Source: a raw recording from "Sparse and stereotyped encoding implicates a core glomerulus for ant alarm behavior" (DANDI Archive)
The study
The authors image odour-evoked calcium responses in the antennal lobe, the brain's first smell centre, of living clonal raider ants (Ooceraea biroi), giving alarm pheromones, general odorants or paraffin oil (negative control). It asks how alarm pheromones are represented across glomeruli and how alike this is between individuals.

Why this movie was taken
One of many recordings, from the unilateral alarm pheromone set; not chosen for what it shows, so it may be uneventful. A worker 97-104 days into adulthood (ObirOrco-QF2, 15xQUAS-GCaMP6s, ie1-DsRed) receives 3% 4-methyl-3-heptanone from 2.3 to 7.3 s. GCaMP6s in olfactory sensory neuron axons brightens as calcium rises. Right antennal lobe; nominally up is lateral and right anterior, but the picture may be rotated or mirrored. Two-photon maximum projection of 8 planes (35-140 µm deep, 15 µm apart), so depth is lost; 40 volumes about 1.2 s apart, 0-47.18 s; 0.385 µm per pixel. Left: fluorescence, dim planes brightened, fixed contrast. Right: largest dF/F among planes against the first two volumes, black 0% or less to white +150%; falls are not shown. Sideways shifts were corrected, but movement or depth drift can cause speckle, patches or bright edges; bleaching is uncorrected.

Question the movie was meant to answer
Does calcium signal in the antennal lobe change around the odour, and if so where, when and for how long?

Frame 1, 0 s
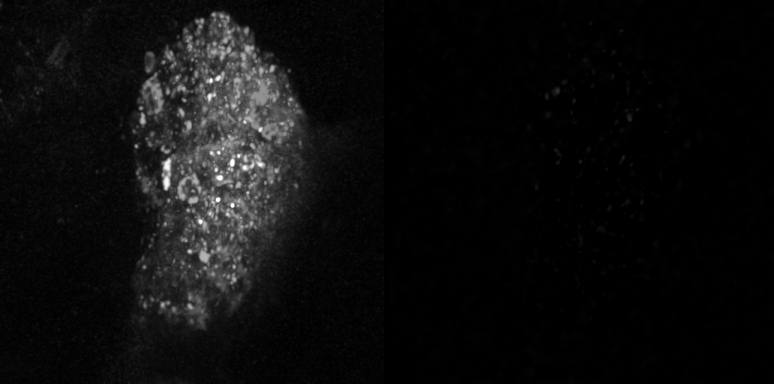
The right antennal lobe is at rest, about 2 s before the alarm pheromone arrives. Olfactory sensory neurons in the antenna send their axons here. In insects generally, neurons sharing an odorant receptor converge on the same glomerulus, where they synapse onto projection neurons and local interneurons; clonal raider ants have roughly 500 glomeruli. Odorant opens receptor-Orco channels in the antenna, spikes travel to the axon terminals, and calcium enters there. Because GCaMP6s is driven through Orco, it reports this sensory input rather than the output of the lobe.

The axons carry enough resting GCaMP6s signal to outline an elongated lobe packed with overlapping glomeruli. A few terminals form rounded, ring-like or patchy fields, probably individual glomeruli with denser innervation at their rims. The many compact bright spots could be terminal swellings, indicator aggregates or autofluorescent granules in this older worker; brightness alone does not show activity.

The dF/F map is nearly empty, with only faint scattered specks and no glomerulus-shaped rise. This volume is part of its own baseline, so that near-silence is partly built in and does not exclude steady spontaneous firing. The test is whether 4-methyl-3-heptanone recruits a few glomeruli or many, and for how long.

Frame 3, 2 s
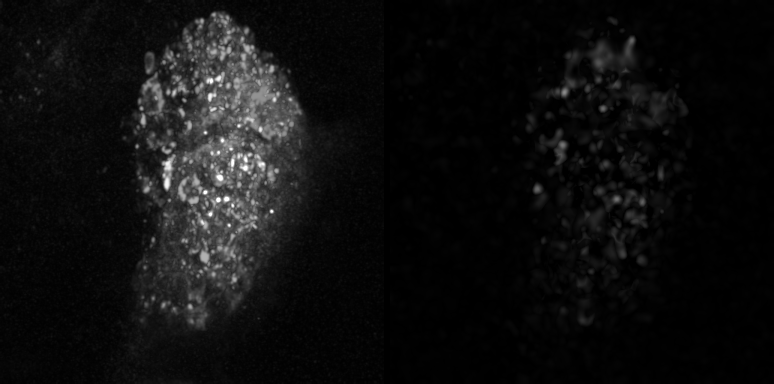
The lobe is at the edge of odour onset: by the volume spacing, this third volume falls near 2.4 s, just as 4-methyl-3-heptanone is switched on. Many sites across the lobe now show modest apparent rises, mostly compact spots, with softer patches at the nominally lateral end and along the anterior side.

Sensory neurons can respond within a fraction of a second, so early calcium entry is possible, but this pattern does not look like selective glomerular recruitment. Axon terminals and granules have changed in outline at the same time: the bright elongated structure has narrowed, and the nearby ring-like field looks different. That suggests the brain shifted in depth, perhaps because the ant or its antennal lobe moved, bringing other structures into the imaged planes. This is also the first volume outside the baseline, so some of the contrast with earlier volumes is built in. The softer patches are the better candidates for real calcium entry if they persist or grow.

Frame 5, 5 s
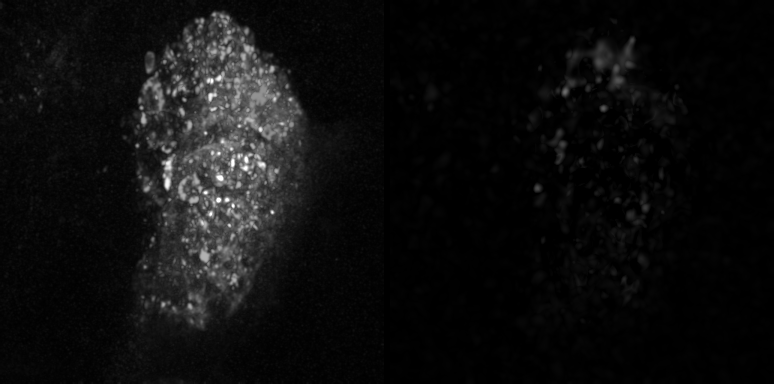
About 2.5 s into the pulse, the lobe shows no broad calcium rise to 4-methyl-3-heptanone. Instead, most of the apparent rises across its middle and medial parts persist one volume into the odour and then fade while odour is still on. Sensory axons can adapt, but a mix of granules and irregular outlines dimming together fits the brain settling back toward its baseline depth better than many glomeruli switching off.

The lateral end behaves differently. Its soft patch persists at a steady level, with a small new bright area beside it, so sensory axons there may be taking up calcium, probably in one or a few glomeruli. This is tentative: the patch was already present at odour onset, and it lies at the lobe's edge, where movement easily mimics a rise. The anterior patch has weakened, making it a poorer candidate than I suggested earlier. A sustained lateral signal that decays after the odour ends would strengthen the case for a response.

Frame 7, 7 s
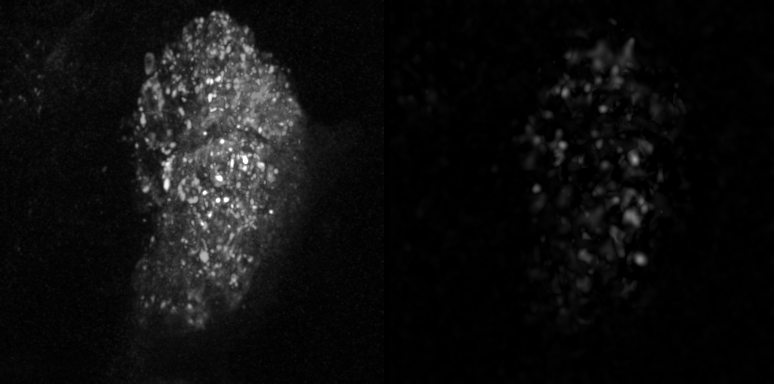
As the pulse ends, calcium is probably rising in a few odour-responsive glomeruli on the anterior side of the lobe. A compact site in the middle lobe climbs from about 20% above baseline at 5 s to 50% at 6 s and 75% at 7 s, with a fainter partner beside it on the anterior side. A territory nearer the medial lobe climbs from about 20% to 60%, mostly in the last volume, and a smaller site medial to it also brightens. Raw fluorescence at the middle-lobe site rises with the map while the tissue around it barely changes.

A start more than 2.5 s into the odour is late for receptor neurons, which usually respond within a second. Slow delivery is a likely reason: in this laboratory's later protocol, diverting air through the odour vial had a 3 s delay [PMC11265976]. In a repeat 3% trial on this ant, the middle-lobe pair and the territory brighten at the same positions between 6 and 8.5 s, although its background patches behave differently. That favours sensory input over displacement.

The brain has shifted in depth again too: the smooth anterior field has changed texture, and many weaker scattered patches, including the lateral one, could come from that.

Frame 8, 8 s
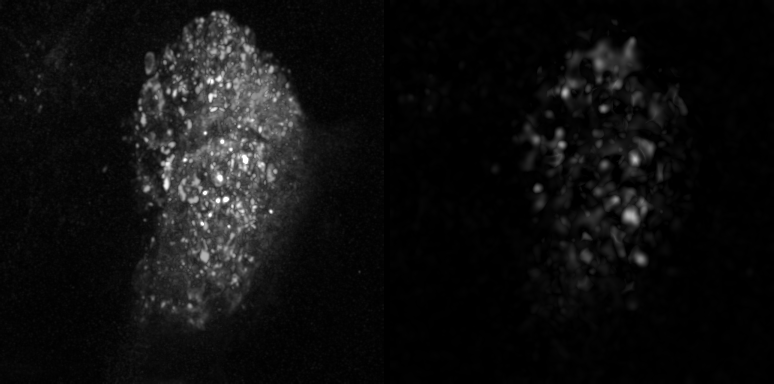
About 1.2 s after the odour ends, the anterior glomerular signals are still growing. The middle-lobe site reaches about 93% above baseline and its anterior partner nearly doubles to 56%. The territory toward the medial lobe climbs from about 60% to 100%, so these are the strongest rises in the lobe. Continued firing would be needed for growth after nominal offset, and that is plausible if the pheromone reached the antenna late or lingered there. In other insects, too, receptor neuron axons can keep calcium raised after an odour ends [PMC5960692].

The rest of the lobe brightens at the same time, probably because the brain continues to drift in depth. The lateral patch grows broader and stronger, the smooth anterior field has become hazier, a ring-like outline is clearer near the anterior margin, and new rises there include thin curved edges. The rebound of the lateral patch weakens it as a calcium response, because a single odour pulse should not make it soften and then grow again. The compact anterior sites should decline over the coming seconds if they are odour-evoked, whereas a lasting displacement would hold them in place.

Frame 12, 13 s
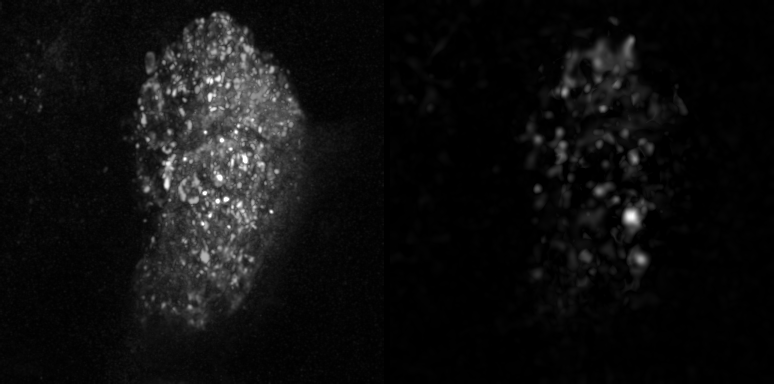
Two glomerular time courses now separate. The middle-lobe pair has passed its peak: its stronger member falls from about 90% above baseline at 8 s to about 70% at 13 s, and its partner follows. The territory of sensory axon terminals on the anterior side toward the medial lobe keeps rising to about 140%, nearly 6 s after the odour ended. Its small medial neighbour levels off near 80%.

The pair's rise and fall is what a transient sensory response should look like. The longer growth in the territory would mean that its axons are still firing, perhaps because pheromone lingers at the antenna or its receptor stays active longer. The bright core is about 5 µm across at half height, so it could be one small glomerulus or part of one. Its raw fluorescence brightens more modestly, by up to about a third at most, as expected when one plane is hidden among others in a projection. Different glomeruli often respond to one odour with different kinetics, so the diverging courses do not argue against a shared cause.

The lateral end stays raised with little change, which fits displacement better than decay.

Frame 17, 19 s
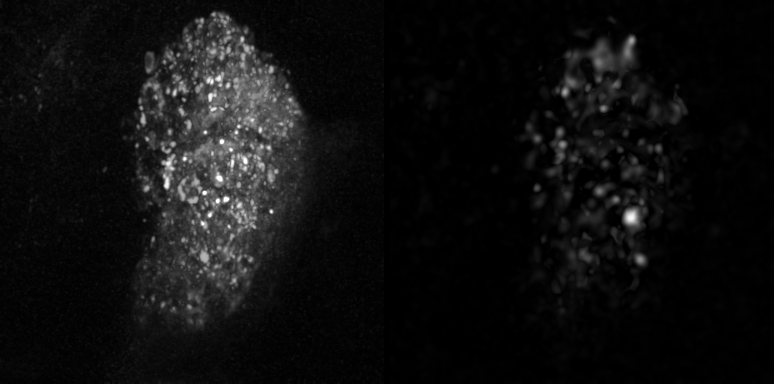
The standout anterior territory of axon terminals has stopped rising and stays high, near 140-145%, to 18-19 s, about 12 s after the odour ended. The plateau touches the top of the displayed range, so small changes at its peak could be hidden. GCaMP6s usually loses most of its signal within a few seconds once firing stops, so these axons are probably still active, perhaps because pheromone lingers at the antenna. In this ant's trial with 48% of the same pheromone, the territory also stays high for more than 10 s after the odour, which supports a slow sensory response.

The middle-lobe pair keeps fading smoothly, its stronger member from about 65% to 35%, as expected when firing ends and calcium clears. The territory's medial neighbour falls only slightly. Many other sites, including the lateral end, stay raised, so recovery is confined to a few glomeruli.

In the last volume, faint rises appear together through the middle lobe and along the anterior margin, and fine spots sharpen in the raw fluorescence. This is probably another small brain movement: the fading pair takes no part in it.

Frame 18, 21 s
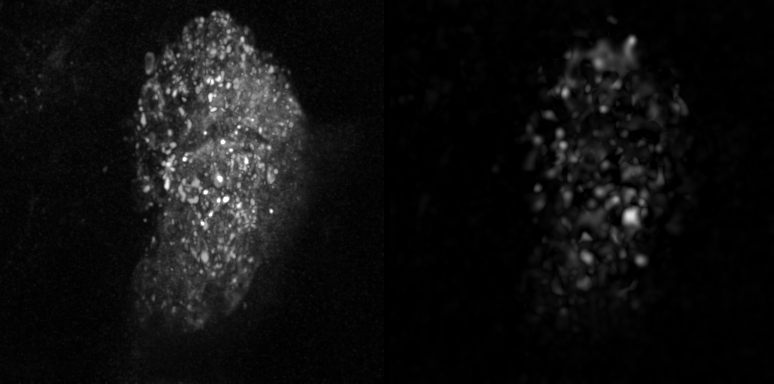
The axon terminals show another scattered set of apparent calcium rises about 14 s after the odour ended, most likely because the brain has moved again. Sites across the middle and medial lobe strengthen together, including new patches toward the posterior side of the medial lobe. Meanwhile the ring-like field breaks up into fragments, and a dark cleft across the middle lobe becomes sharper, with little positive dF/F along it. Sensory firing alone would brighten terminals without redrawing these boundaries, so the tissue has probably shifted in depth. Some spontaneous firing could be hidden within it.

The odour-responsive sites go the other way. The standout anterior territory starts to come down, from about 138% to 126%, and the middle-lobe pair keeps fading, its stronger member to about 25%. Falling while surrounding patches rise is hard to explain by displacement and fits calcium clearing from those terminals. The patches that brighten just lateral to the territory are different sites from that pair. The lateral end softens slightly but remains raised, still without a clear return to baseline.

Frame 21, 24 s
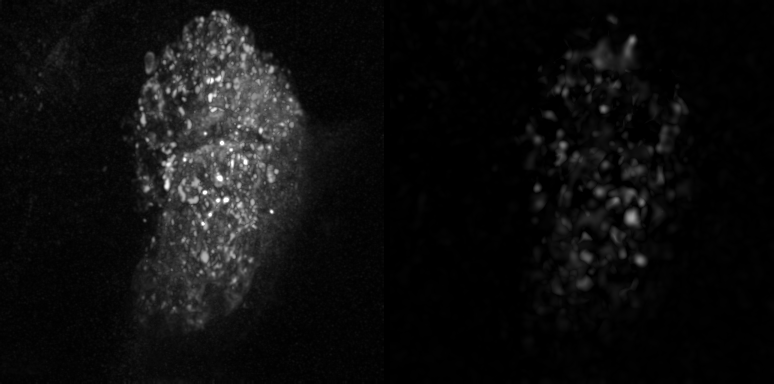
The standout anterior territory of sensory axon terminals clearly loses calcium signal, falling from about 125% above baseline at 21 s to 90% at 24 s. GCaMP6s clearance alone would not wait so long after the odour, so firing in these axons has probably been winding down. The middle-lobe pair stays low, near 25%, well below its peak at 8-10 s. In the last volume, the lateral end and many middle-lobe patches also weaken. That shared dimming fits another depth shift, perhaps with bleaching, at least as well as calcium removal, but the territory's fall began before it.

A compact patch, perhaps one glomerulus, appears within one volume at 22 s at the anterior margin of the lateral-to-middle lobe, then softens through 24 s. The fast rise and slower fall could be a spontaneous burst in its axons, since no odour is being delivered. However, thin edges strengthen beside it, and by 24 s the nearby cleft and fine terminal outlines have changed in the raw fluorescence, so displacement remains the likelier explanation.

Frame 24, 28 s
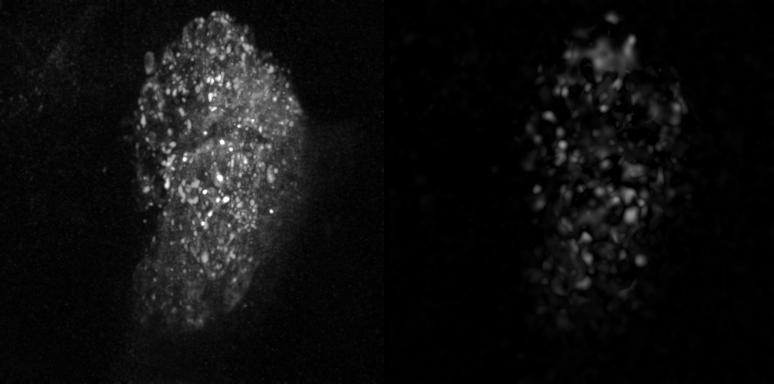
The apparent calcium signal in the sensory axon terminals rebounds about 20 s after the odour ended, mainly at the lateral end and in the middle lobe, probably because the brain has moved again. The lateral patch broadens and brightens by 25 s and stays raised to 28 s. This weakens bleaching as an explanation for its dip at 24 s, since bleaching would not reverse.

The standout anterior territory keeps a modest downward course, while patches just lateral to it strengthen until the nearest is almost as bright. Separate glomeruli could fire independently, but the cleft across the middle lobe also becomes less distinct in the raw fluorescence, and dark-edged rises persist nearby, favouring a change of focus. The middle-lobe pair does not join this rebound: its stronger member is now down to about 12%, close to baseline, so its calcium has largely cleared.

The anterior-margin patch that looked like a possible spontaneous burst fades through 27 s. Slow calcium clearance could do that, but adjoining tissue just lateral to it brightens meanwhile, so displacement remains likelier.

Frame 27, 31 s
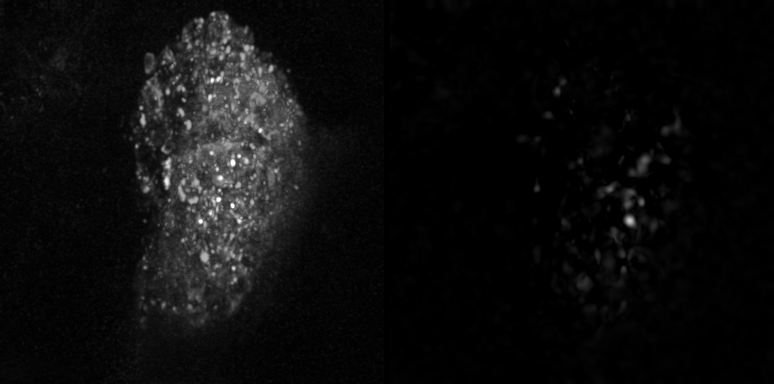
The lobe loses nearly all its apparent calcium signal in a single volume about 24 s after the odour ended, most likely because the brain has shifted back toward its baseline depth. Through 30 s the pattern of sensory terminals hardly changes. By 31 s the lateral patch and most of the scattered middle and medial sites are gone. GCaMP6s releases calcium too slowly for so many glomeruli to go dark together in about 1.2 s. In the same step, the raw fluorescence redraws terminal outlines and granules and sharpens the cleft across the middle lobe. Falls are not displayed, so some sites may now be below baseline.

This largely rules out the lateral patch, which I had kept as a possible odour response: its long elevation was probably displacement.

The standout anterior territory survives as a smaller, brighter core, with weaker patches lateral to it. Those axons could still be firing, but the core's abrupt change in shape suggests that focus contributes there too.

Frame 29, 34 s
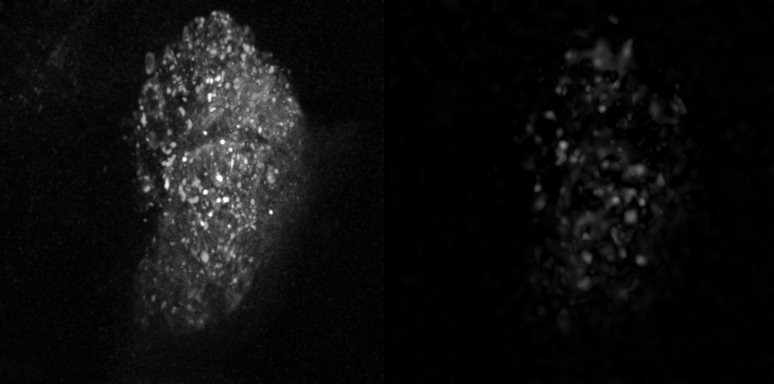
The antennal lobe shows its closest return to rest at 33 s, then apparent calcium rises reappear across it in one volume, about 27 s after the odour ended. Renewed brain movement is the likeliest cause. At 33 s most scattered sites are near or below baseline; by 34 s the lateral end, posterior margin and middle lobe are raised together, while the raw fluorescence redraws granules and terminal outlines. Dark-rimmed rises beside new patches also fit displaced structures. A spontaneous burst could raise calcium this fast, but would not move these outlines. The lateral patch's return with the rest further weakens it as an odour response.

The standout anterior territory remains as a compact core at 33 s, when little else is raised, and falls from about 75% to 55% by 34 s while other sites jump up. Remaining calcium from its slow odour response fits that independent decline, although its broader, dimmer form shows that focus still shapes it. The middle-lobe pair stays near baseline through the jump, as it should if its response is over.

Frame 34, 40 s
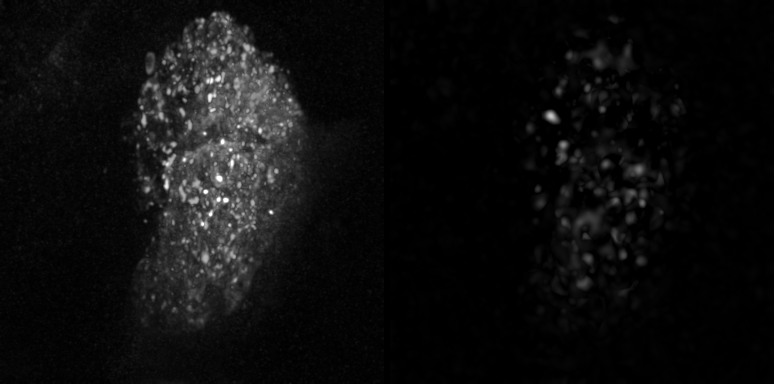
Sensory axon terminals at one compact site on the posterior margin, in the lateral-to-middle lobe, probably take up calcium about 28 s after the odour ended. A faint spot at 34 s brightens sharply by 35 s, peaks near 36 s at more than 110% above baseline and declines only slightly through 40 s. Neighbouring sites and the lobe's outlines stay largely in place, unlike the earlier lobe-wide jumps, so this is probably a local event. Its delay sets it apart from the anterior glomeruli and argues against a direct response to 4-methyl-3-heptanone; spontaneous firing in axons of one small glomerulus is plausible. GCaMP6s would normally fall further in 4 s, so firing would have to continue; a structure drifting into focus and staying there remains possible.

The standout anterior territory fades gradually toward its neighbours' level, continuing its slow recovery, and the middle-lobe pair stays near baseline. A broad posterior patch in the middle-to-medial lobe strengthens to 36 s, then weakens slightly. By 40 s much of the lobe dims together, favouring slow drift or bleaching over shared calcium clearance.

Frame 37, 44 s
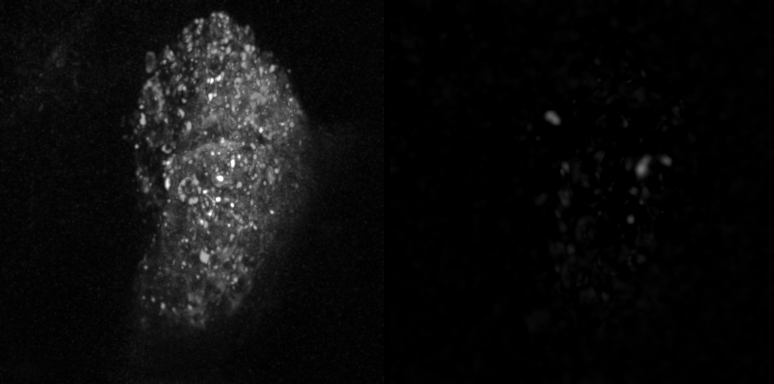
The antennal lobe loses nearly all its apparent calcium signal between 42 and 44 s, about 36 s after the odour ended, as the brain probably settles back toward its baseline depth. The pattern holds through 41 s. By 42 s the lateral patch fades, and by 44 s almost every scattered site is gone, too abruptly for GCaMP6s to report shared calcium clearance. Over the same volumes the ring-like posterior field regains its outline in the raw fluorescence, as at rest.

The compact posterior site stays bright to 42 s, then loses roughly half its signal in this shared drop. That makes it a weaker candidate for spontaneous firing than I judged at 40 s, since focus evidently contributes, although its survival when most sites are dark leaves some local calcium rise possible. A patch on the anterior side of the middle lobe also persists, but it changes shape and gains a curved neighbour, which suggests displacement. Neither site is timed like an odour response.

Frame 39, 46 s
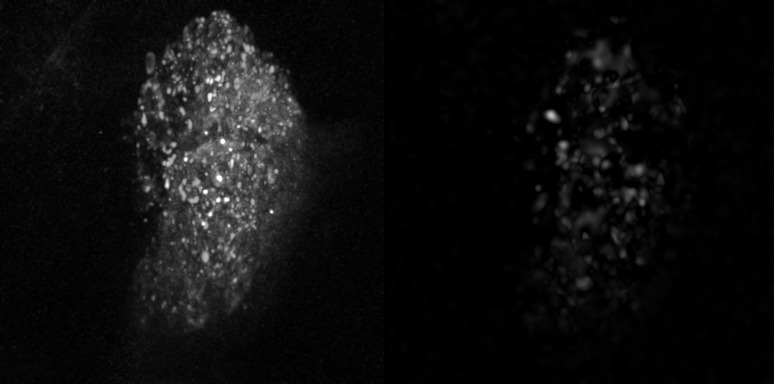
The antennal lobe leaves its near-resting state again about 39 s after the odour ended, most likely because the brain has moved once more. Apparent calcium rises return faintly by 45 s and strengthen by 46 s at the lateral end, through the middle lobe and into the medial lobe. At the same time, the posterior ring-like field breaks into fragments and many granules sharpen in the raw fluorescence. A burst in sensory axons could raise calcium this quickly, but would not redraw these structures.

The compact posterior site strengthens a little by 45 s and then more with this shared rise, as it dimmed with the shared drop before 44 s. Focus therefore shapes its signal, though spontaneous firing in its axons remains possible. The persistent anterior patch in the middle lobe shrinks and loses its curved neighbour, supporting displacement.

The middle-lobe pair that rose late in the pulse stays near baseline, and the standout anterior territory stays low, near 30%. These glomeruli do not follow the lobe when it shifts, which separates their earlier odour-timed signals from the movement seen here.

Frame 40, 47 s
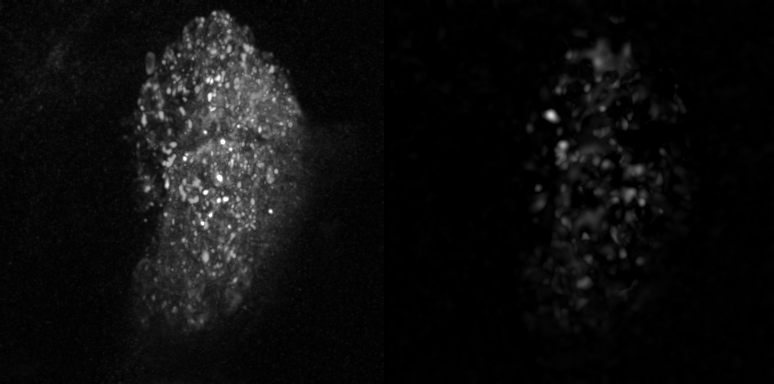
The antennal lobe changes little in this last volume, about 40 s after the odour ended. Nearly all the patches that returned by 46 s stay in place, including the broad lateral one and the cluster on the anterior side of the middle lobe, while granules and terminal outlines in the raw fluorescence largely hold. The brain has probably paused at its new depth, since displaced tissue keeps its pattern for as long as it stays displaced.

The compact posterior site remains the strongest, and its medial neighbour brightens slightly. Sensory axons there could be firing spontaneously, but more than 10 s of elevation that dips and recovers with the rest of the lobe fits a change of focus at least as well.

The recording therefore ends with the lobe still displaced but with the odour-responsive glomeruli recovered or nearly so: the middle-lobe pair is near baseline and the standout anterior territory is at about a fifth of its peak. The response to 4-methyl-3-heptanone was sparse, late and slow to decay. Weak or brief responses elsewhere could still be hidden by the movement.

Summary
Olfactory sensory neurons carry odour information from the antenna to glomeruli, where calcium entering their axon terminals brightens GCaMP6s. Because expression is Orco-driven, the movie reports this input rather than the output of projection neurons. Two processes overlap. The first is a sparse response: a pair of small sites on the anterior side of the middle lobe rose from about 6 s, peaked at 8-11 s (about 93% and 64% above baseline) and faded almost to baseline by about 25-30 s. A territory nearer the medial lobe rose from 7 s, stayed near 140-145% from 13 to 18 s and then fell slowly, to about 30% at the end. The second is repeated brain displacement in depth: scattered patches, including the lateral one, appeared at 2.4 s, grew from 6 to 8 s, vanished near 31-33 s, returned at 34 s, dropped at 44 s and came back by 46-47 s, with raw outlines redrawn in step. A compact posterior site brightened separately at 35 s.

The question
Yes, in a few places: calcium signal probably rose around the odour in two or three anterior glomeruli, starting about 4 s after nominal onset and outlasting the 5 s pulse by some 10 s (half-decay of the stronger middle-lobe site, near 18 s) to more than 20 s (the territory). These sites fall while the lobe shifts further from its baseline depth, so displacement does not explain them. In a repeat 3% trial on this ant the same places rise at 6-8.5 s, and with 48% the territory responds more strongly and longer. Sparse responses to this pheromone are also reported in younger adults of this species [PMC11265976]. Most other patches, including the lateral end, follow movement. A weak or brief response among them could be hidden, and no paraffin oil trial was compared.

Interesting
1. The responses start late and decay at different rates. Delivery lag and lingering pheromone could delay and prolong all of them; glomerulus-specific receptor kinetics could explain why the territory outlasts the pair. That the responses are real I hold with moderate to high confidence; the cause of their length is a guess. Measuring odour at the antenna, with repeated pheromone and paraffin oil trials, would separate these.

2. Axons at the compact posterior site may have fired spontaneously from 35 s, well after the odour. Confidence is low: the signal lasted over 10 s and dipped and recovered with the lobe. Odour-free recordings with a calcium-insensitive label in the same axons, viewed plane by plane, would separate firing from focus.

3. The first shift came in the first volume after the baseline, before any glomerulus responded, and a similar step occurs in this ant's other recordings. An alarm reaction to the pheromone is therefore an unlikely cause of that step; the start of scanning, airflow or the built-in baseline contrast fit better. Whether later shifts reflect the ant's muscles or haemolymph pumping is unknown. Filming antennae and body during randomised pheromone and oil trials would test it.

